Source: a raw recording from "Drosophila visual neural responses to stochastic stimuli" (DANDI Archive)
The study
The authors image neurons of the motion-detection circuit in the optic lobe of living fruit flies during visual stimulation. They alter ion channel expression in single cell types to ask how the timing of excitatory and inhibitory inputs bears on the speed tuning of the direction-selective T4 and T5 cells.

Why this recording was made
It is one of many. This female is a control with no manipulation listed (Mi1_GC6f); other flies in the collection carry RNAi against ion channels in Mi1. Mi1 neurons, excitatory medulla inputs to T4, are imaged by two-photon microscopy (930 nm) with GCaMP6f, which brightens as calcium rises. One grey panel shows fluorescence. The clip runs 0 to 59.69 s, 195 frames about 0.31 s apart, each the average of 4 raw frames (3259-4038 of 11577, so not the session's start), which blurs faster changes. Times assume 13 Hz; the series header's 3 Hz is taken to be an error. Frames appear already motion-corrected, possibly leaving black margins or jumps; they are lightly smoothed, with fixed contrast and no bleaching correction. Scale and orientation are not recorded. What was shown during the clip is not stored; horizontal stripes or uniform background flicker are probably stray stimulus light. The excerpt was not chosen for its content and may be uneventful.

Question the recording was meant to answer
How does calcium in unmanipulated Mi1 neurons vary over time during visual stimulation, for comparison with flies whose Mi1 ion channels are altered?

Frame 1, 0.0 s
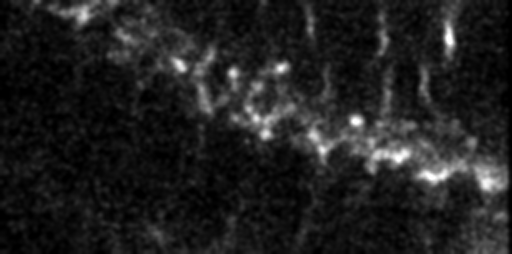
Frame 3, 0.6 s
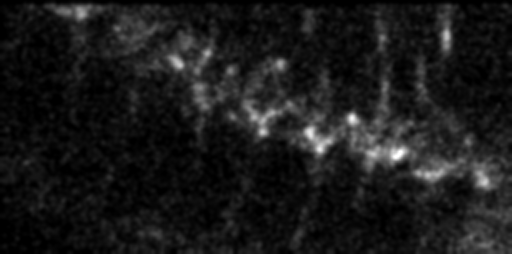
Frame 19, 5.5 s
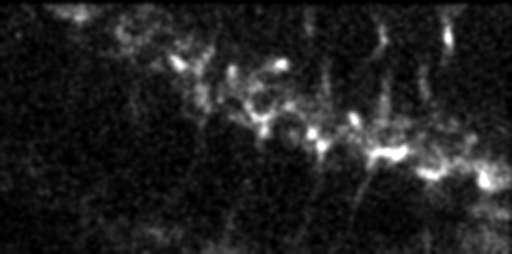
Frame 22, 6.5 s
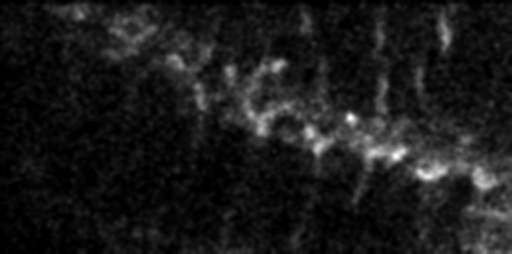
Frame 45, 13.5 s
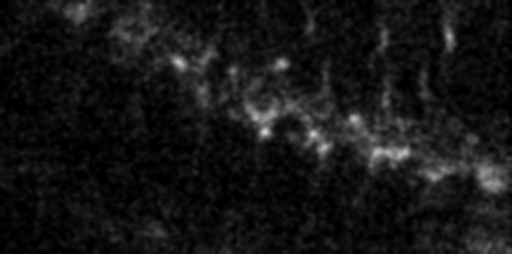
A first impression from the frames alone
A 10 s calcium cycle with a sharp boundary between adjacent Mi1 columns. Frames: the end columns rise near 5.5, 16.0, 25.8, 36, 45.8 and 55.7 s and fall near 0.6, 10.8, 20.9, 30.8, 40.6 and 50.8 s. Averaged over the halves, the neighbouring flat arbor changes by 7% or less. Low-phase frames such as 11.7, 33.8 and 54.5 s show the flat arbor bright beside dim end arbors. Established: each Mi1 samples one point of visual space, and in other flies it answers long light steps with a transient and plateau. Inference: an alternating stimulus covers only part of the imaged map, so the boundary marks a stimulus or screen edge. Alternatively, the flat-arbor cells are visually driven but unresponsive, or not in the responsive plane.

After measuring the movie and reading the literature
Fly neurons follow a ten-second flickering-light schedule
In this fly, calcium in visual neurons rises and falls about every 10 seconds in step with changes in stray light that probably comes from the visual display, strongly in some patches of neurons and only weakly in others beside them.

What could not be tested comes first: there is no stimulus log, receptive-field map or second focal plane, and local-haze subtraction was not run. The cause of the neighbour difference is therefore open.

The observation holds. The end arbors are 30-37% brighter in one half of a 10 s cycle, positive in 5 of 6 cycles each, and the shafts above 56-57% brighter, in 6 of 6; the flat arbor changes by 7±4% and the pair by 5±5%. End arbors exceed the flat arbor in 6 of 6 cycles. The step lies at x 400-408, repeats in both movie halves and survives motion, focus and common-mode controls. But the flat arbor is weakly modulated, not silent, and the map is a patchwork: strong and weak sites alternate further left. Haze beside the end arbors also cycles, so their amplitude may be partly out-of-plane.

The cycle is most likely the stimulus schedule. Tissue-poor corners act as an accidental photodiode: the darkest keep the same mean but fluctuate more from frame to frame in the Mi1-bright half (7.0 against 4.3 counts), with lower row-stripe noise, each in 6 of 6 cycles and with consistent phase in four patches. Dark patches nearer tissue do change mean, one patch shows no stripe change, and some dark pixels are clipped, so the patches are imperfect sensors. All five other movies show 0.1 Hz stray-light variance; four of five show the arbor cycle as their top frequency. I infer two flicker regimes alternating every 5 s, probably slower and faster.

The first reader's stimulus edge is weakened, not excluded. The flat arbor's fast covariance with three other sites is 2.3-2.6 times larger in the high half, in 5-6 of 6 cycles, suggesting that it receives the stimulus yet hardly shifts its mean. Against this, its own variance rises in only 4 of 6 cycles, and the dark background's fractional fluctuation also rises, so scattered light or common gain may contribute. Several alternations along the band fit a single edge poorly. Differences between terminals, sublayers, depth or baseline remain; the upper sublayer swings more than the lower at the same place.

A lead from one animal: the para RNAi fly is brighter in the opposite stray-light half, in 5 of 5 cycles. A different protocol is possible.

The source paper could not be opened. The nearest paper opened, PMC6823504, imaged Mi1 at the same rate under full-field stochastic flicker with other indicators. Stimulus-locked Mi1 calcium is ordinary; only the neighbour difference, in one fly, is left as possibly new.

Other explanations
1) Stimulus or screen edge (first reader's choice), about 25%. For: abrupt step at the same x in both sublayers. Against: amplitude alternates several times along the band; flat arbor shares epoch-dependent fast signal. Not excluded, because scattered neighbour light or a common gain could create that sharing: dark background correlates 0.45-0.67 with arbors, its fractional SD also rises (0.067 to 0.124), and flat-dark covariance rises too (p 0.055). The flat arbor's own variance is higher in only 4 of 6 cycles, and SD over mean barely differs (0.140 against 0.123).
2) Flat-arbor cells visually unresponsive, about 10%; same evidence for and against.
3) Optical plane, sublayer, haze or resting indicator as sole cause, about 20%. For: at x 408-456 the upper sublayer swings 0.29-0.36 and the lower 0.19-0.22; cycling haze lies beside the end arbors.
4) Motion or focus: under 3%. Focus has a small 0.1 Hz term (0.03, z 3.7) and vertical shift a marginal one (z 2.7), but covariates change nothing.
5) Stray light adding to arbor signal: rejected; dark fast SD 3-7 counts against 58-78 in the flat arbor.
6) Spontaneous rhythm: very unlikely, given the lock to dark-patch statistics.

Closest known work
Nearest opened: PMC6823504: Mi1 arbors imaged at about 13 Hz under full-field stochastic binary flicker, with bleed-through of stimulus light noted. Same cell type, frame rate and likely stimulus family; it uses voltage and glutamate indicators, and the passages read show no 5 s alternation or neighbour comparison. Left as new: only that, in one fly, neighbouring Mi1 sites differ in mean calcium change between epochs.
PMC10882054 (opened): heterogeneous Tm9 wiring without spatial order; same idea of column differences, different cell, connectomic.
PMC11450186 (opened): luminance gain control in Tm neurons; different cells.
PMC8371135 (opened): Tm9 and CT1; Mi1 only in a scheme in the passages read.
PMC7485980 (opened): serotonin; Mi1 only as a receptor-expressing cell.
PMC7003801 (contrast adaptation): not open; a lead only.

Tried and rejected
Motion and focus covariates: no effect. Repeat of the fast sequence at 10, 20, 30 s: none (|r| 0.2 or less). Fast variance by half in single sites: higher in 3-6 of 6 cycles; divided by the mean it is lower in the high half at both shafts, the right end arbor and site 135, so it does not by itself support the account. Contrast switching at equal flicker speed: less likely, since row stripes move opposite to frame variance, but not excluded. other3: arbors not dominated by 0.1 Hz, while its dark mean does cycle (z 8.3); so 'similar mean light' is claimed for the main movie only. First script failed on an import.
Processing: averaging four raw frames blurs fast flicker and limits the speed reading; 1 px smoothing could soften, not create, the step; fixed contrast clips 9% of pixels in the darkest patch to black, which can distort dark means and variances; saturation is 0.02%. The 60 s excerpt holds six cycles. None of these would make a 10 s arbor cycle that differs between sites.

